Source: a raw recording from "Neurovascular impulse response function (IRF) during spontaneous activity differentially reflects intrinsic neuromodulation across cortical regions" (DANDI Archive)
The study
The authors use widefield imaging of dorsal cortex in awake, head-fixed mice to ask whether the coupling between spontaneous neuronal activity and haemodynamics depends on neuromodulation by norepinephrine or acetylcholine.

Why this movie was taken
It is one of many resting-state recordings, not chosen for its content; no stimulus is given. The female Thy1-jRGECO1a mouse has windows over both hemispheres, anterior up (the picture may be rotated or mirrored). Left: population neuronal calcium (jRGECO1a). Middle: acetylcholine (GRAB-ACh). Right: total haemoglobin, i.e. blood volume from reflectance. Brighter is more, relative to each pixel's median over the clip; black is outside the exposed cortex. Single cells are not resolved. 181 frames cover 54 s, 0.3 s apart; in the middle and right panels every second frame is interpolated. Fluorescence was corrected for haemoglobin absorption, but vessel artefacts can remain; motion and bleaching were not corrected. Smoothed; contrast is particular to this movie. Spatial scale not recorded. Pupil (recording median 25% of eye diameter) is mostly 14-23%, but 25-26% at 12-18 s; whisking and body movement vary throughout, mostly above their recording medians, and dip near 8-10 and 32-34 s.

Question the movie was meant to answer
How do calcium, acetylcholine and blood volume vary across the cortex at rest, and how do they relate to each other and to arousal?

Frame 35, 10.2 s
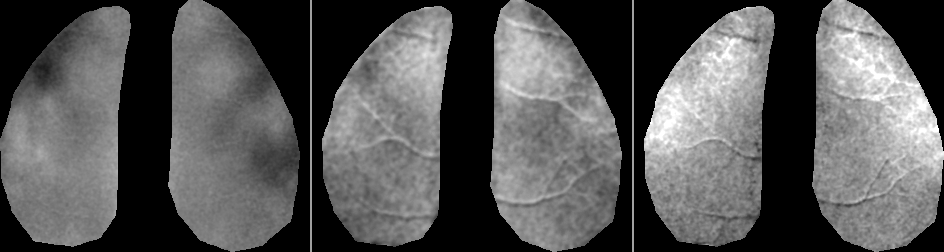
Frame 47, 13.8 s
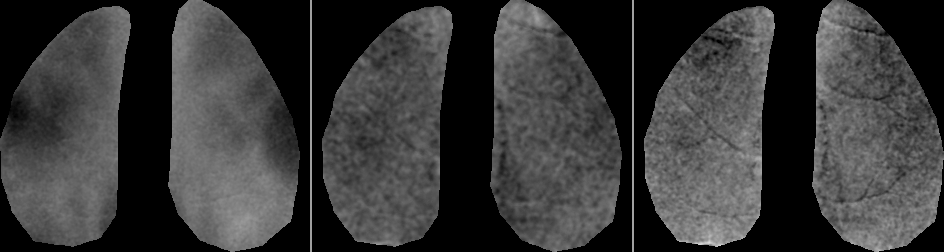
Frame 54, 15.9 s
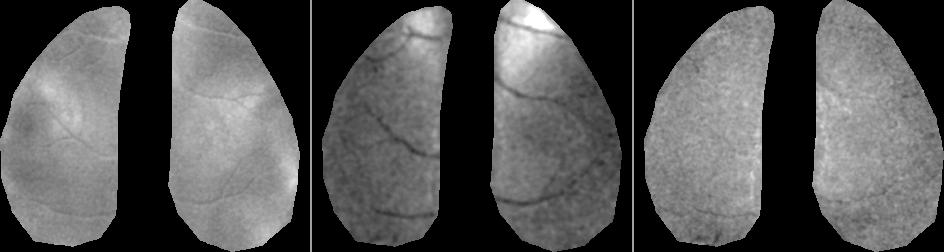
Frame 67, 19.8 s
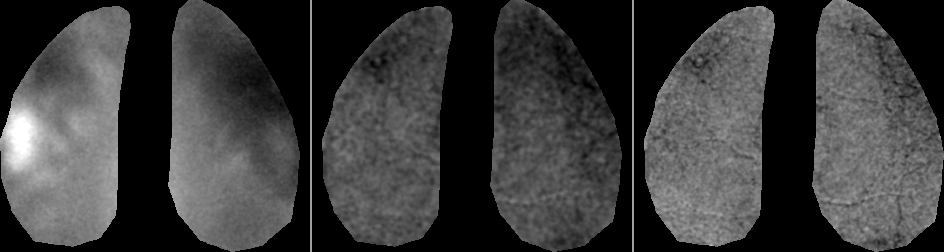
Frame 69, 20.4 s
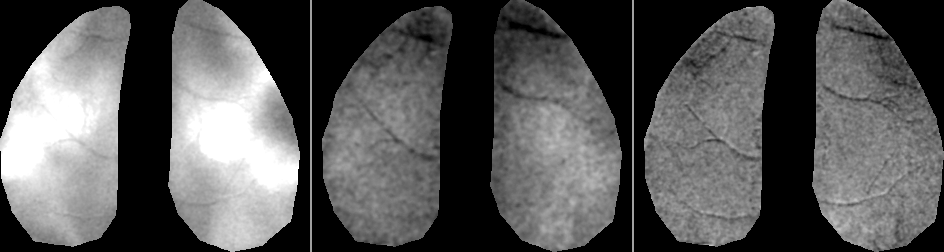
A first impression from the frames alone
Vascular response does not scale with burst size: the biggest burst has a modest response, a weaker one lights the arterial tree. The strongest calcium burst (20.4 s) is followed at 21.6 s by a modest blood-volume rise with fine branches. Weaker mid-cortical firing at 33.0-34.2 s is followed at 34.8 s by bright branching trunks from both lateral margins, and firing at 9.3-9.6 s precedes one of the largest tissue rises (10.8 s). At 34.2 s GRAB-ACh was very high; at 20.4 s it was low frontally. This bears directly on the study question: cholinergic state may set coupling gain. Duration is a simple rival, since the 20.4 s burst was brief while right mid-cortical firing lasted over 1 s.

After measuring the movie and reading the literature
Longer firing, not taller bursts, tracks blood-volume rise
A strong but brief burst of brain activity and a milder but longer one were followed by blood-volume rises of about the same average size, and from place to place the difference followed total activity rather than peak height; whether acetylcholine also changes the response cannot be decided from this short clip.

What cannot be settled comes first. A positive control shows that this clip could seldom reveal acetylcholine changing the strength of coupling: with 15% of blood-volume variance driven by calcium, an injected gain of 0.5 per SD was missed in 3 of 3 simulations, and calcium here explains about 3%. The cholinergic idea is unsupported, not refuted.

The pictures are as described. The 20.4 s burst is the tallest of the clip, clipped at white over 18% of the cortex; the later mid-cortical firing peaks at under half its mean height; the branching trunks at 34.8 s persist over frames 116-119.

The claimed contrast in response is mostly one of level. Blood volume rose 1.38 uM after the tall burst and 1.22 uM after the later firing, from different starting points, against sample scatter of 0.62 uM. Using the mean starting level reverses the order (1.01 and 1.21 uM), and 10 to 17% of all moments in the clip show rises this large. So these two events do not show a stronger response to weaker firing.

Duration explains what difference there is better than height. The positive calcium integrals are 1.93 and 1.88 %.s. Over 77 tiles, the difference in rise between the events follows the difference in integral (rho about 0.5) and not in peak (about 0). Across recordings, integral relates to rise beyond time-shifted controls in 5 of 6 movies, peak in 4 of 6, so blood volume does scale loosely with burst size.

Several results go against a purely local-calcium reading. Frontal cortex gained 1.08 uM with almost no calcium of its own, bursts at 2.7 and 12.9 s gave little rise, and net integrals disagree with the minimum-start rises. Starting level correlates with rise no more than arithmetic predicts. Adding acetylcholine as a separate term lifts held-out prediction from 0.03 to 0.39 and evens the two residuals; but its signal shares the fine vessel pattern of haemoglobin (0.80), so contamination, shared arousal and a direct vascular action remain open.

The nearest opened work is PMC3488699, on ongoing fluctuations shaping evoked blood volume, and PMC4922613, on global arousal-linked fluctuations in awake mouse. The dataset record reports state-dependent failure of calcium-based prediction, tied to norepinephrine; the paper could not be opened. Display levels, clipping and sparse sampling could produce much of the impression. Cause is inferred throughout.

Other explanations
1. Cholinergic gain (first reader). For: ACh higher around 34 s than at 20.4 s. Against: calcium x ACh adds nothing beyond shifted controls in 0 of 5 ACh movies (main 0.382, null max 0.402), and the two highest-ACh bursts (2.7, 12.9 s) had the smallest rises of six. But with 15% of variance calcium-driven, an injected gain of 0.5 per SD was found in 0 of 3 simulations in the main movie and 1.0 in 2 of 3 (both 3 of 3 at 40%); in rec_16137784 it was never found, and in 740 and 788 false positives equalled hits or nearly so. Real driven variance is about 3%. Not refuted. About 8%.

2. ACh or arousal acts additively, or shares a driver. For: adding ACh raises held-out R2 from 0.03 to 0.39 (shifted max 0.04), ACh leading by about 0.3 s (r 0.68); it brings the residuals at the two events to +0.44 and +0.34 uM, nearly equal. That is favourable to an acetylcholine- or state-related account. Against: GRAB shares the fine vessel pattern of HbT (median 0.80), so absorption residue or common motion may explain it. As contributor about 35%.

3. Motion, pressure and sparse sampling. The leading fine HbT mode is image shift, with dark midline veins in some frames. Contributes to amplitude, not to the branching shape. About 30% as contributor.

4. Saturating response to peak. Possible, about 10%; peaks also predict rise in 4 of 6 movies.

5. Norepinephrine movie (880): the sensor's partial correlation with rise is -0.30, p 0.03, the direction the source describes; one movie only.

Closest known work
Nearest opened: PMC3488699, anaesthetised rat whisker cortex: size and phase of ongoing blood-volume fluctuations contribute to trial-to-trial response size, ascribed to linear superposition. Same: variable apparent response on an ongoing fluctuation. Differs: evoked, anaesthetised, no calcium or ACh measured in the text read. My starting-level correlation does not independently test it.

PMC4922613 (opened, passages): awake mouse visual cortex; haemodynamics as local plus global components, the global one correlating with pupil. Same: blood volume moving without local activity, as frontally here. Differs: no neuronal or ACh sensor.

PMC11209646 (opened, passages): voltage and haemodynamics differ regionally in their relation to arousal. No ACh.

PMC11177117 (opened, passages): the same sensor combination, as a methods paper; passages read show no gain test.

PMC7758068 and PMC10592480: openings only.

Left as new: nothing general; only this description of two events in one clip.

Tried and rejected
Starting level versus rise: dropped as evidence, since its time-shift null matches it in the main movie (-0.65 vs -0.69) and in most others. A negative ACh partial of -0.49 shrank to -0.30, within its null, once starting HbT was included. The a check vessel mask used frames 117 and 119 and favoured that event; repeated with independent vessels. Gain test given a positive control and found weak.

Could processing have made it? Median subtraction plus fixed contrast makes levels look like responses, and clipping hides true peak height: if clipped pixels exceed white by 5%, the first integral rises by 0.27 %.s. Calcium is one raw frame in three and HbT one in six with interpolation, so true peaks and integrals are uncertain by an unknown amount. Widefield pixels average depth and cells. The excerpt was 54 of 600 s.

Cannot be run here: full 10 Hz recording, movement and pupil matching (2 s means only), uncorrected fluorescence.

